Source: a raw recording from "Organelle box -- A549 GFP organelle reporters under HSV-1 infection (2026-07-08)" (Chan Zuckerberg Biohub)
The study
Live A549 human lung adenocarcinoma cells, each well carrying one GFP-tagged organelle marker, were left uninfected or given mCherry-tagged herpes simplex virus 1 (HSV-1) at MOI 3 and imaged by spinning-disk confocal every 3 h. The collection allows organelles to be compared with and without virus.

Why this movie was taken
It is one field of well B1 (virus added), one of 32 infected fields with this marker (wells B1, C1); 18 uninfected fields (A1, D1) are the controls. It was not chosen for what it shows and may be uneventful. Top left: GFP-SEC61B, endoplasmic reticulum marker, maximum projection that may not span the whole cell depth. Top right: label-free phase reconstructed from brightfield, one plane. Bottom left: the virus's mCherry, which marks infected cells, one plane. Bottom right: Hoechst (DNA), one plane. Seven frames at 0, 3, 6, 9, 12, 15 and 18 h after virus addition; 0.351 µm per pixel. Contrast is fixed, gamma 0.7; the brightest parts can saturate. Bleaching, drift and focus are uncorrected. Cells can move, divide or detach unseen between frames.

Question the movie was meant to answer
Do the ER marker, cell shape, DNA stain and viral mCherry signal change over 18 h after virus addition, and if so, when and in which cells?

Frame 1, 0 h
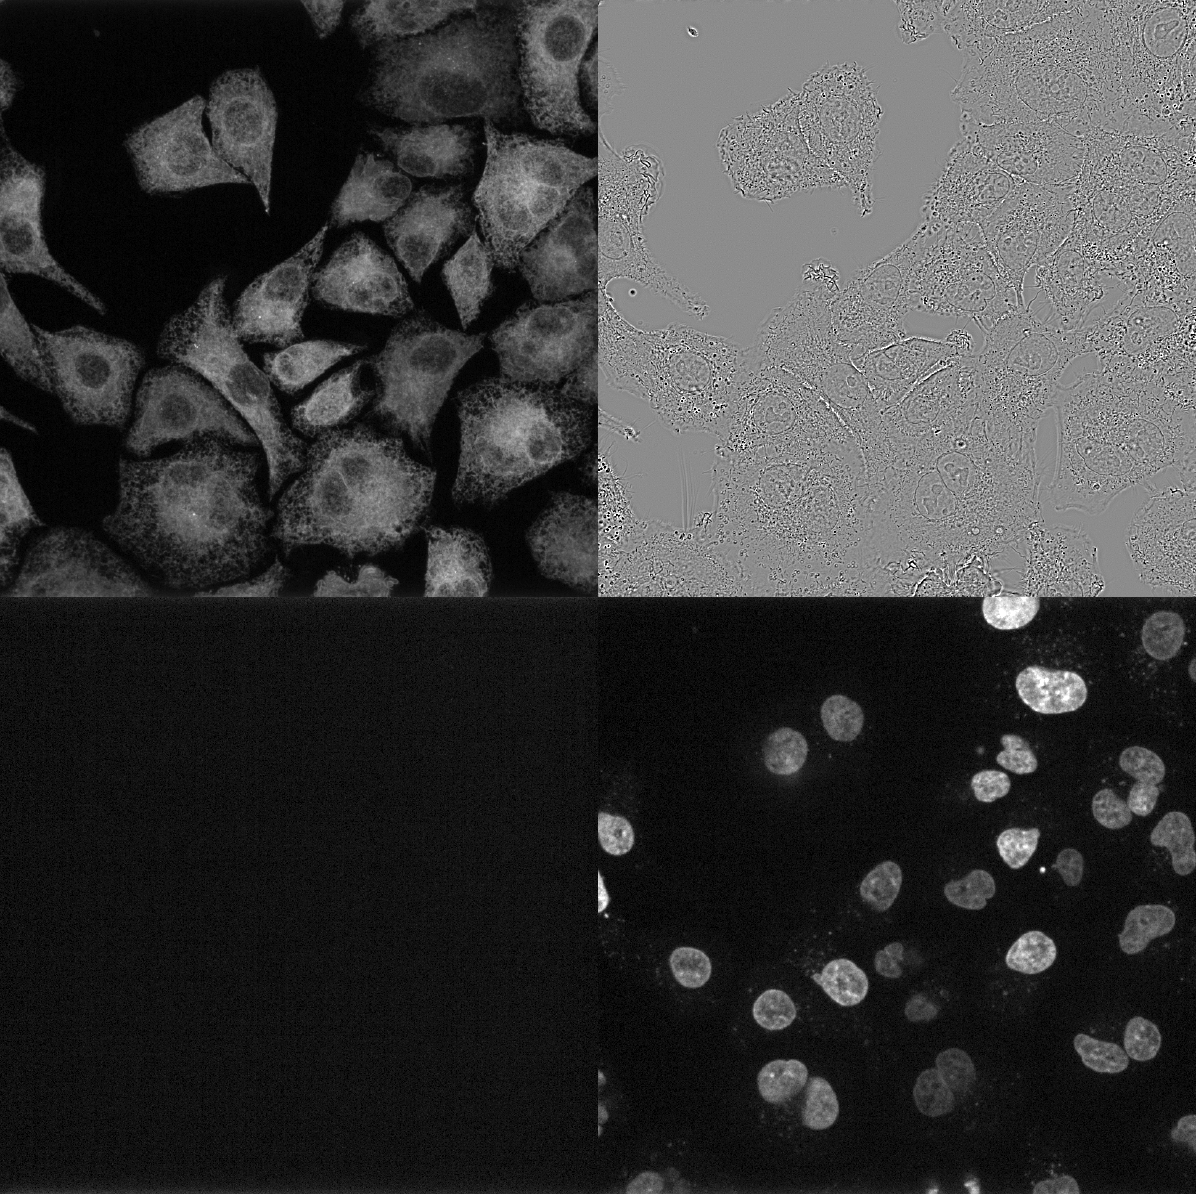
These A549 cells have only just met HSV-1 and still look like a healthy, spread epithelial culture. SEC61B is part of the translocon, the channel that feeds new secretory and membrane proteins into the ER, so its GFP tag outlines the ER and the nuclear envelope continuous with it. Here the ER is dense around nuclei, traces their rims, and thins into a fine network of tubules toward the edges of the broad, flat cells.

In other work, HSV-1 capsids deliver DNA through nuclear pores, the genome replicates in the nucleus while pushing host chromatin aside, and new capsids leave across the nuclear envelope. Viral glycoproteins are made in the ER, so both compartments probed here are ones the virus uses. At MOI 3, about 95% of cells should receive at least one infectious particle if virus is spread evenly.

No cell shows mCherry above background, as expected before viral gene expression; this cannot tell us which cells have taken up virus. Hoechst shows mostly smooth-edged interphase nuclei with textured chromatin and dark gaps, probably nucleoli. The culture is still cycling: one cell cut by the lower field edge holds two compact, very bright DNA masses about 13 µm apart, either side of a notch in its outline, as in late mitosis. Several cells appear binucleate, and ER and DNA brightness already differ between cells, so later changes must be judged against each cell's own starting state.

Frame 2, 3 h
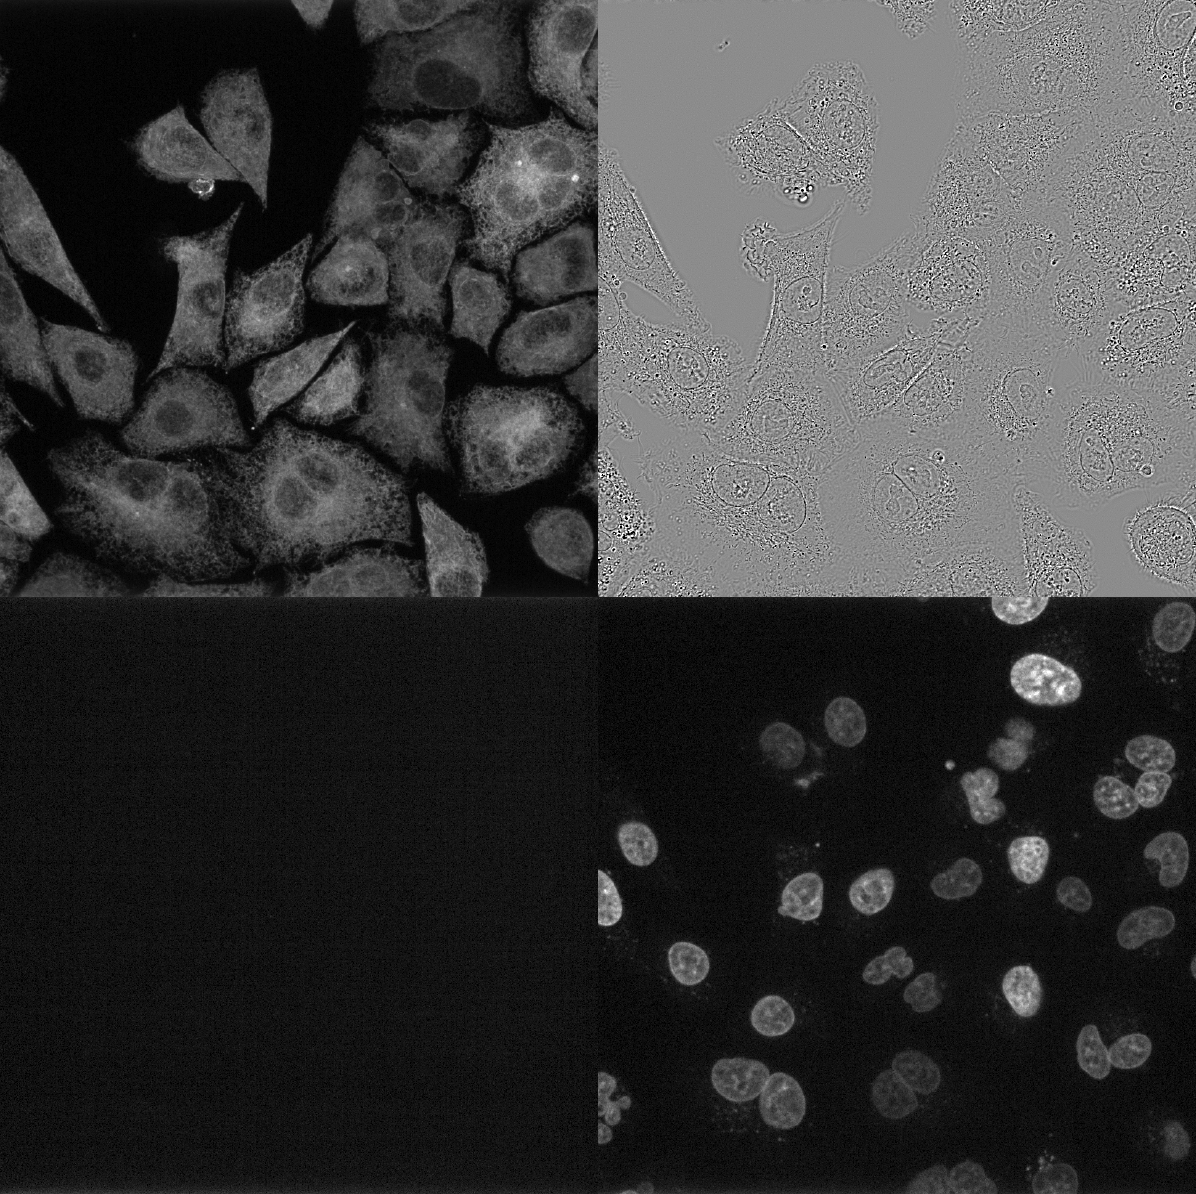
The A549 cells are still behaving as a motile epithelium, with no sign yet of virus-driven remodelling. The spindle-shaped cell wedged among its neighbours has pulled back its tail and carried its nucleus roughly 33 µm toward the open space, still led by a ruffled edge. That probably reflects actin-driven protrusion coupled to rear contraction. The large binucleate cells it had separated have spread into contact, their SEC61B-labelled tubules now reaching the shared border. The ER has followed these shape changes while staying reticular and continuous with distinct nuclear rims.

Where the cell in late mitosis lay at the lower edge, a cell with two adjacent interphase nuclei wrapped in continuous ER now sits. These are probably the daughter nuclei, perhaps without completed cytokinesis, which would be one way this culture makes its binucleate cells, although another cell could have moved in.

mCherry remains at background in every cell. In other work HSV-1 genes are already active by 3 h, but the reporter may switch on later, and mCherry must mature, so infection is not excluded. Hoechst shows no consistent chromatin displacement. A cluster of vesicles carrying SEC61B, with faint Hoechst signal, now abuts one of the isolated pair; it is probably debris from a dying cell, but its origin was not captured.

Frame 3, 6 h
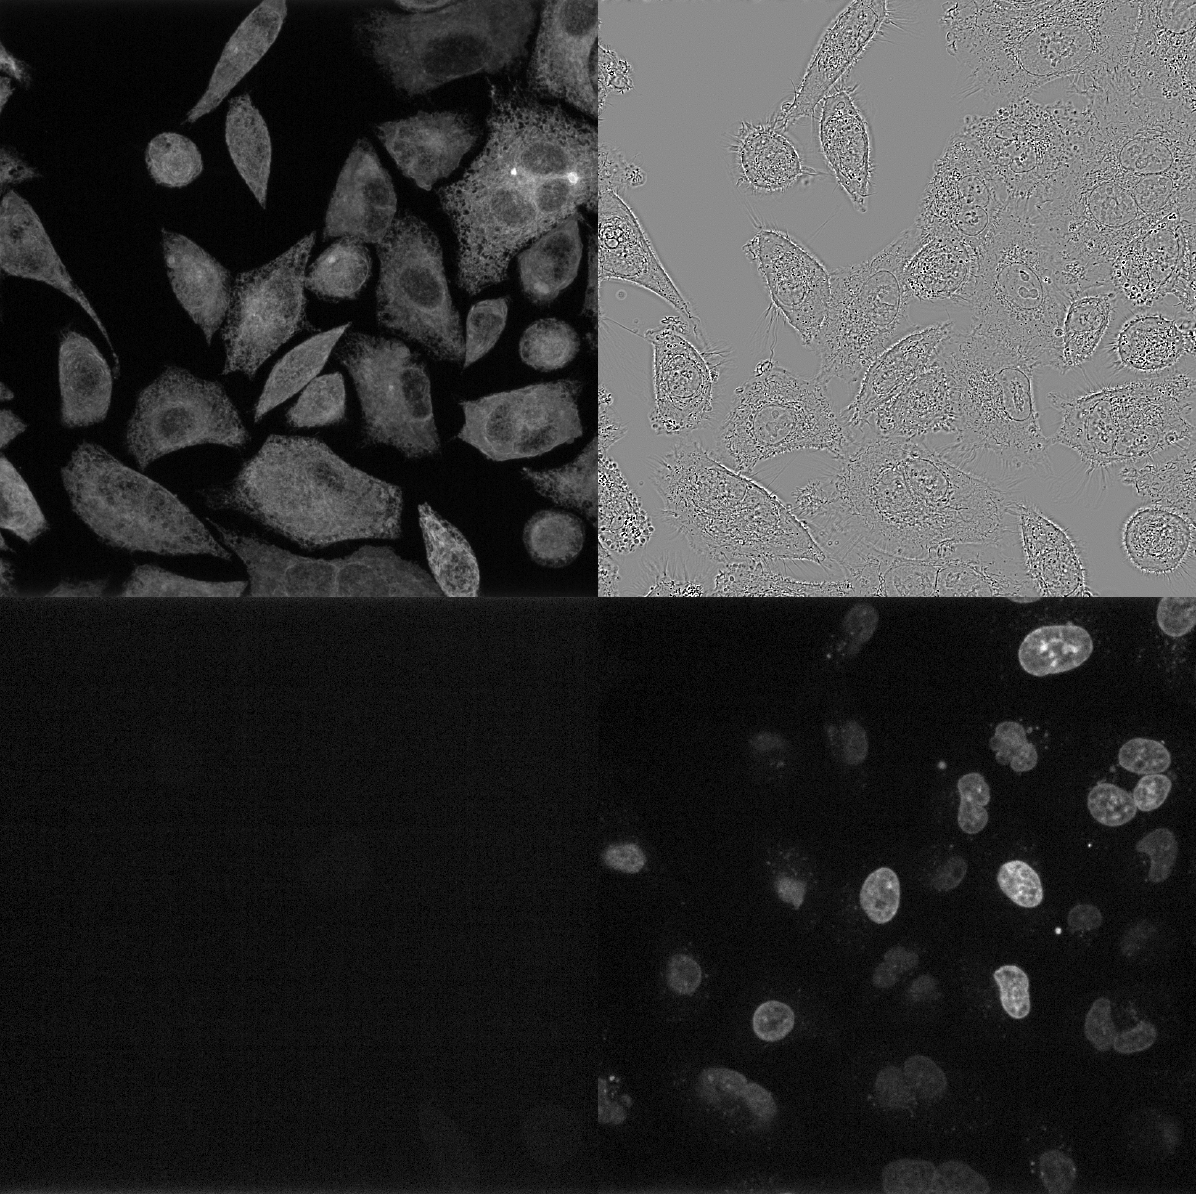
The A549 cells are pulling in and losing their spread shape across much of the field, the first change that fits HSV-1 cytopathic effect. SEC61B-labelled cytoplasm has shrunk from about 58% to 48% of the field since 3 h, whereas cells in three uninfected fields kept spreading, so the contraction goes with virus addition. One of the isolated pair has rounded and the other narrowed to a spindle, while the large binucleate neighbours have drawn back from their shared border. Fine spikes left around shrinking edges are probably retraction fibres. The ER is compacted with the cytoplasm, hiding many nuclear rims; in most cells this looks like shape change rather than ER breakdown. The large multinucleate cell stays spread, with a coarser, hole-filled ER.

mCherry is barely above background in two compact cells near the lower edge, and fainter still in the compact central cell and the rounded one of the pair, so reporter expression is starting in cells that have already contracted. In the spindle among them, SEC61B is already gathered into coarse strands. Most retracted cells show no mCherry, so contraction can precede detectable reporter, or spread to cells not expressing it.

Hoechst has faded by about 40% in the typical nucleus, much more than in uninfected fields, so bleaching alone does not explain it. Nuclei probably rose out of the plane as cells rounded, though viral chromatin displacement is possible. The rounded cells lack condensed chromosomes, arguing against mitosis.

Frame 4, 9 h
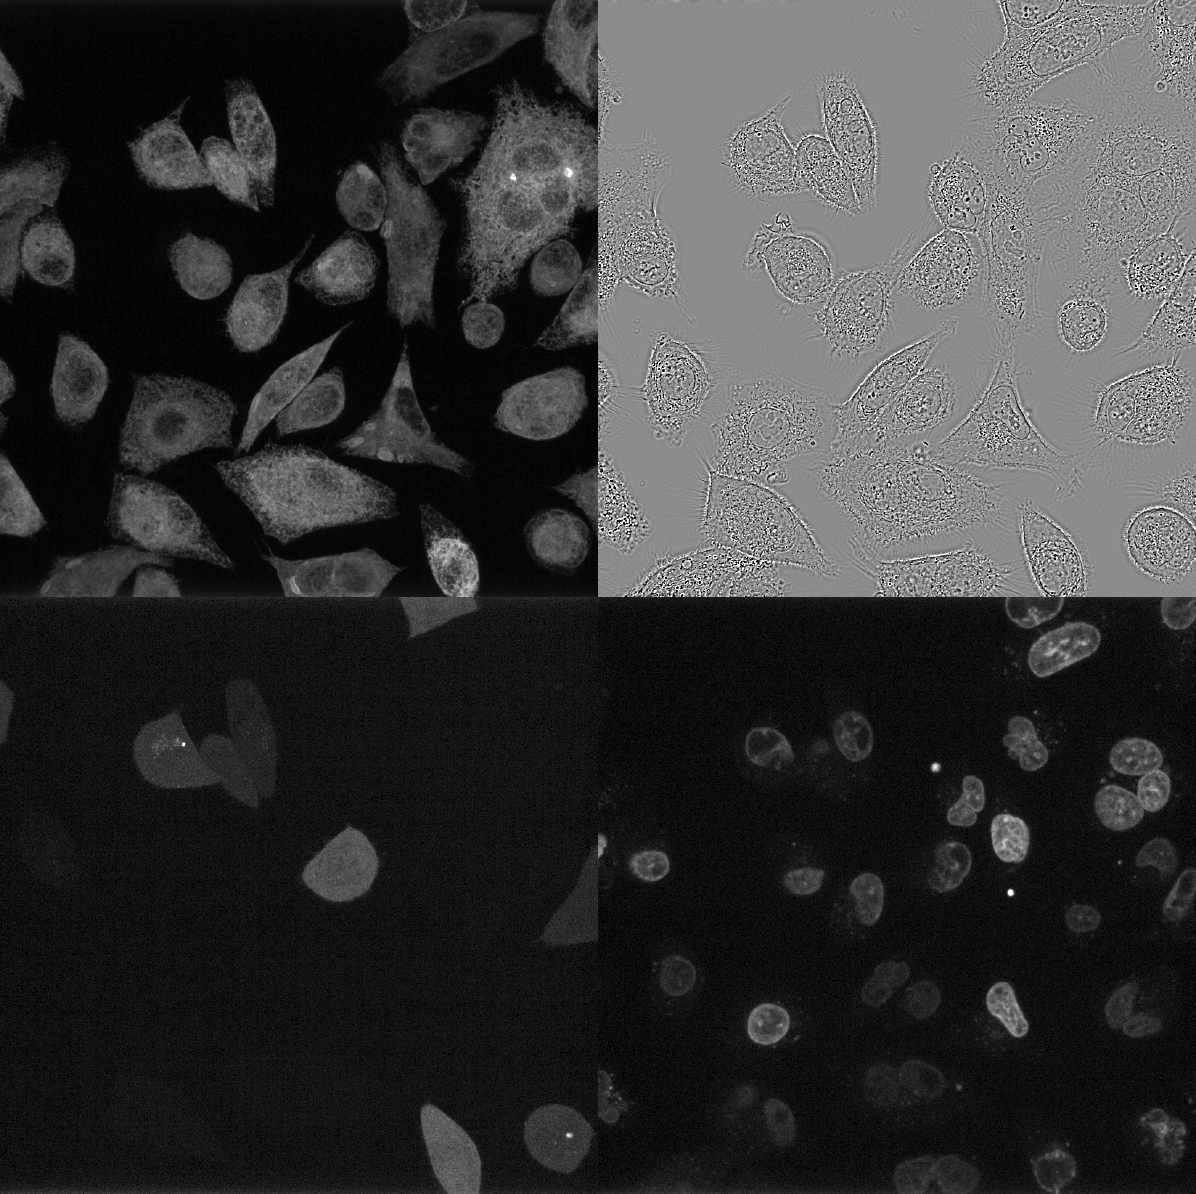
HSV-1 gene expression is now clearly detectable in a subset of A549 cells. The faintly positive cells from 6 h have all brightened, confirming that reporter onset: the spindle at the lower edge is slightly the brightest of them, with the compact central cell close behind. Others have joined, including the rest of the small cluster in the open space. mCherry fills whole cells, nucleus included, so it is probably mostly freely diffusing; a few bright puncta are unexplained.

Several mCherry-positive nuclei have chromatin pushed toward the rim, leaving dark interiors. This fits expanding viral replication compartments, which displace chromatin as they enlarge in other cells (PMC6832731), although no viral DNA or protein is labelled here. The return of Hoechst signal in several contracted cells supports focus as a cause of the 6 h fading.

In the positive spindle cell, SEC61B, already coarse at 6 h, has gathered into a bright mesh around the nucleus. The large multinucleate cell stays spread, with reticular ER, textured chromatin and no mCherry. Some mCherry-negative cells also keep contracting, one into a triangle with dense SEC61B patches along its edge, so shape alone does not identify reporter-positive cells.

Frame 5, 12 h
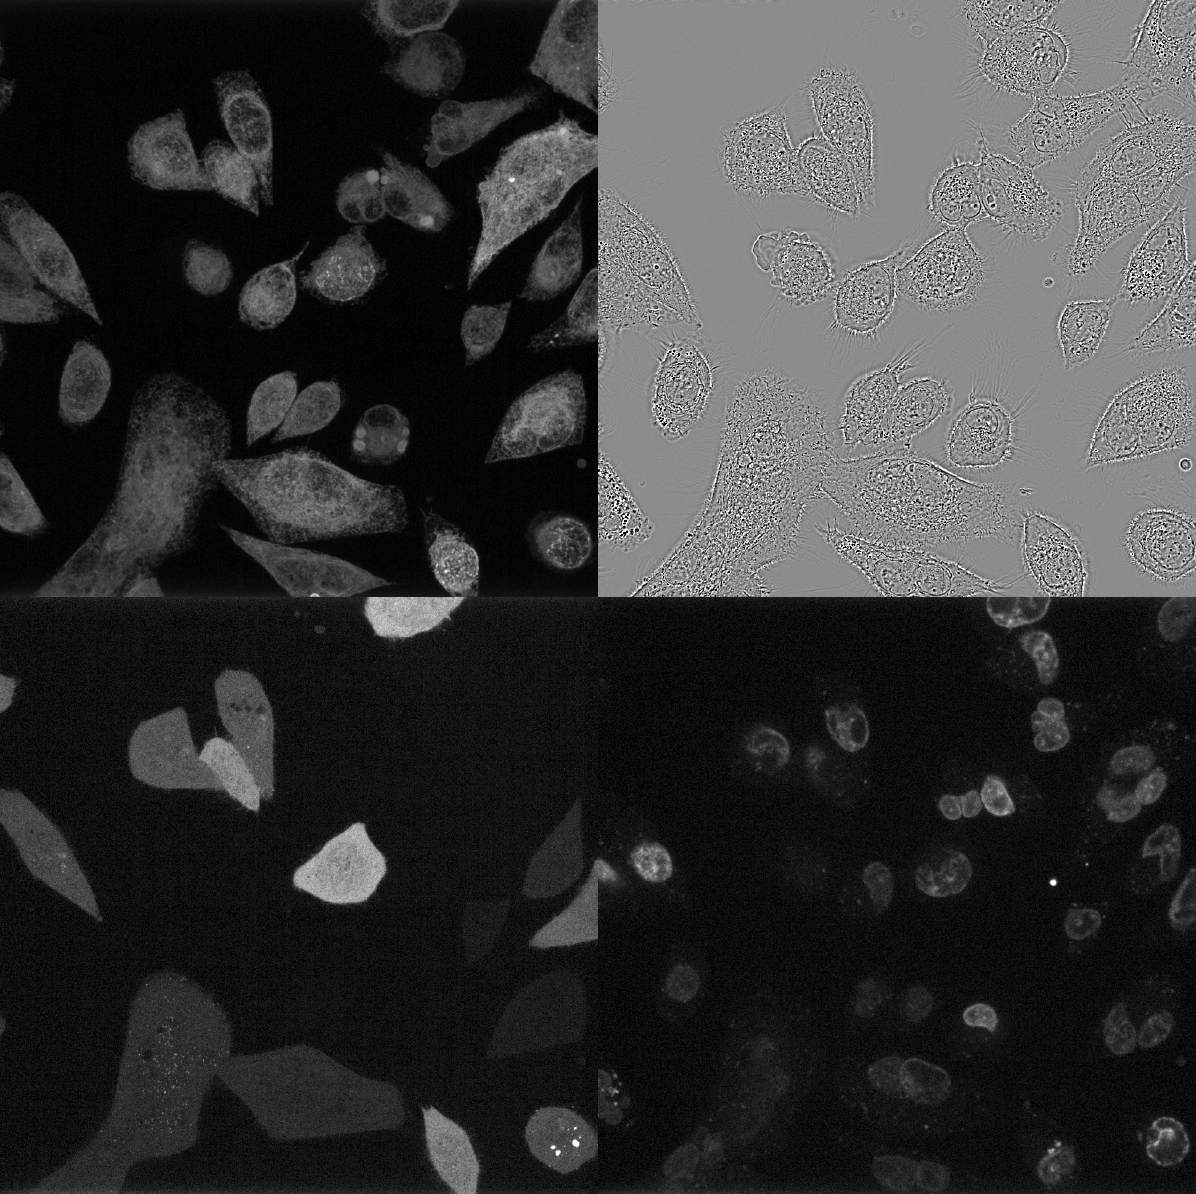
HSV-1 gene expression is both rising and spreading to more A549 cells. mCherry has risen nearly threefold in the central cell and between about two- and sevenfold across the open-space cluster. It is now clear in the broad diamond-shaped cell, which carried at most a trace at 9 h, and faint in several others, so onset is staggered by hours. This could reflect different doses, slower progression or secondary infection; in other work onset varied by more than 3 h between cells under a common inoculation protocol (PMC5671993).

In several positive cells, SEC61B has become coarser and clumped around the nucleus, now in the central cell and the rounded one at the lower edge as well as the spindle. The rounded cell's chromatin forms a rim, fitting continued nuclear remodelling.

Near the lower edge, separate cells have given way to one elongated body with continuous ER and weak mCherry. At 9 h one of the cells there was faintly positive and its neighbour negative; mCherry is now even across the body, as expected if their cytoplasms had mixed. Fusion into a syncytium is plausible, but nuclei are too blurred to exclude cell movement.

The multinucleate cell has finally retracted, still without mCherry. The mCherry-negative triangular cell has rounded, its SEC61B patches now discrete globules; a negative pair shows similar ones. Bright SEC61B bodies also occur in a spread uninfected cell, so these globules need not be viral and differ from the positive cells' mesh.

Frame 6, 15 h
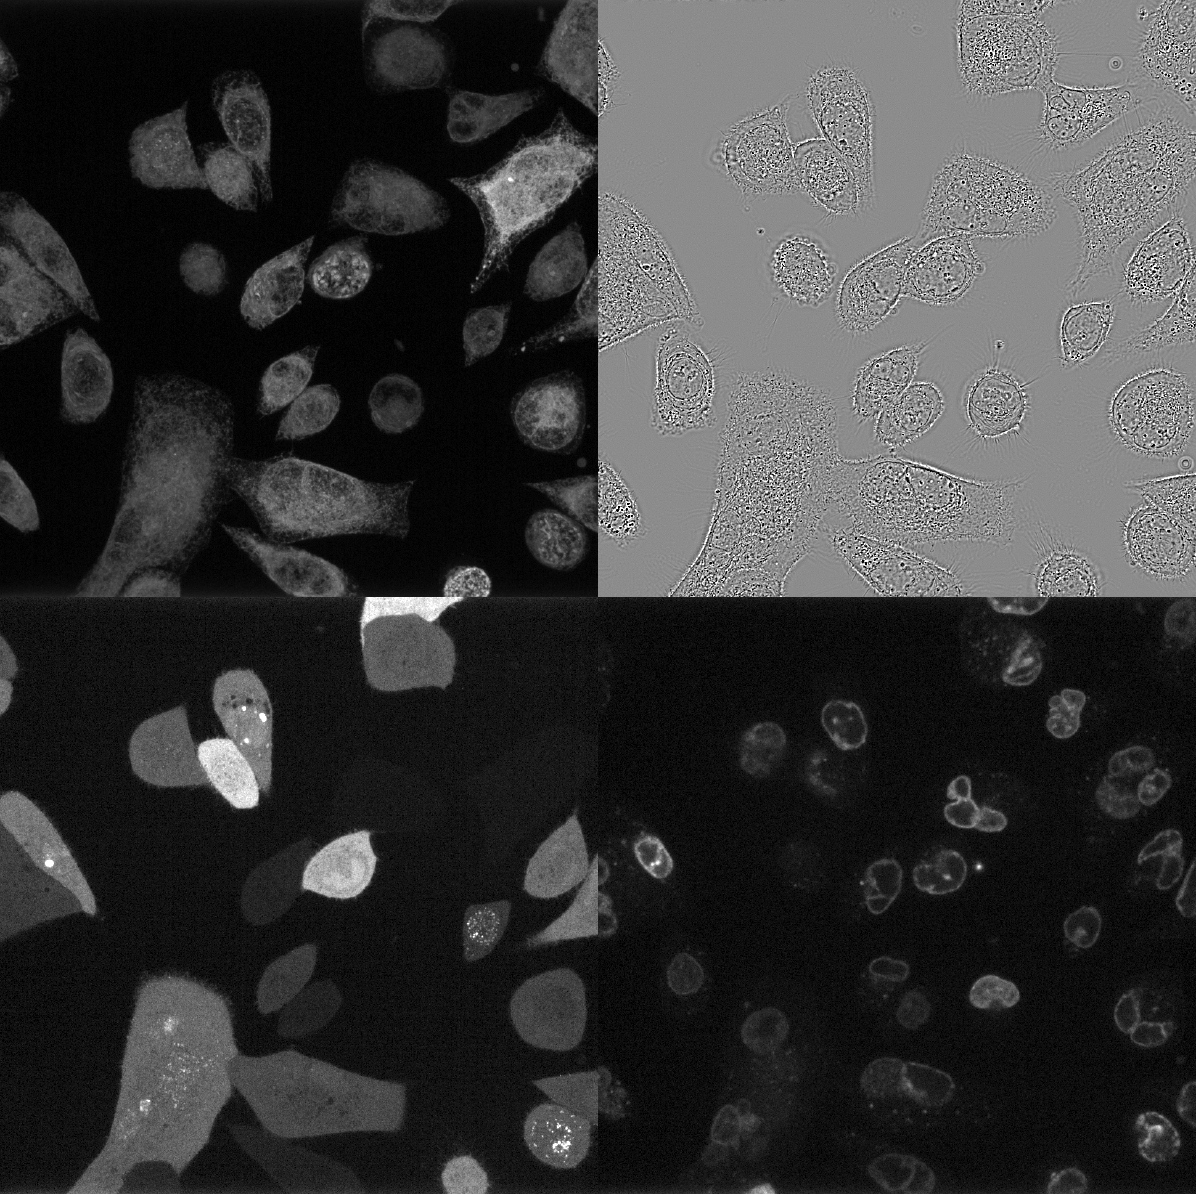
HSV-1 infection is advancing asynchronously, and its nuclear effect has become widespread. Strong chromatin rims around dark interiors now mark over half of the measurable nuclei, up from about one in six at 12 h, while almost none appear in uninfected fields of the same age. Several faint or nearly negative cells are among them, suggesting that nuclear remodelling can precede bright reporter, so low mCherry does not rule out infection.

mCherry has risen further in the open-space cluster and the elongated body, but only slightly in the central cell, which is shrinking. It now appears in the central cell's neighbour, the small pair below it and a cell near the top. It has also gathered into larger puncta, several overlying or beside nuclei. Viral assemblies, protein aggregates or degradative compartments could explain them.

SEC61B now forms a coarse, hole-filled mesh in the central cell and keeps one in the spindle, which has rounded.

The globule-bearing pair, with two nuclei in one cell and one in the other, now appears as one spread cell with three clustered nuclei and barely detectable mCherry. Fusion is plausible, and several nuclei now visible in the elongated body strengthen that case there too, though neither merger was seen directly. The globules have gone here and in the rounded negative cell, so they were probably a reversible ER state, not progressive breakdown.

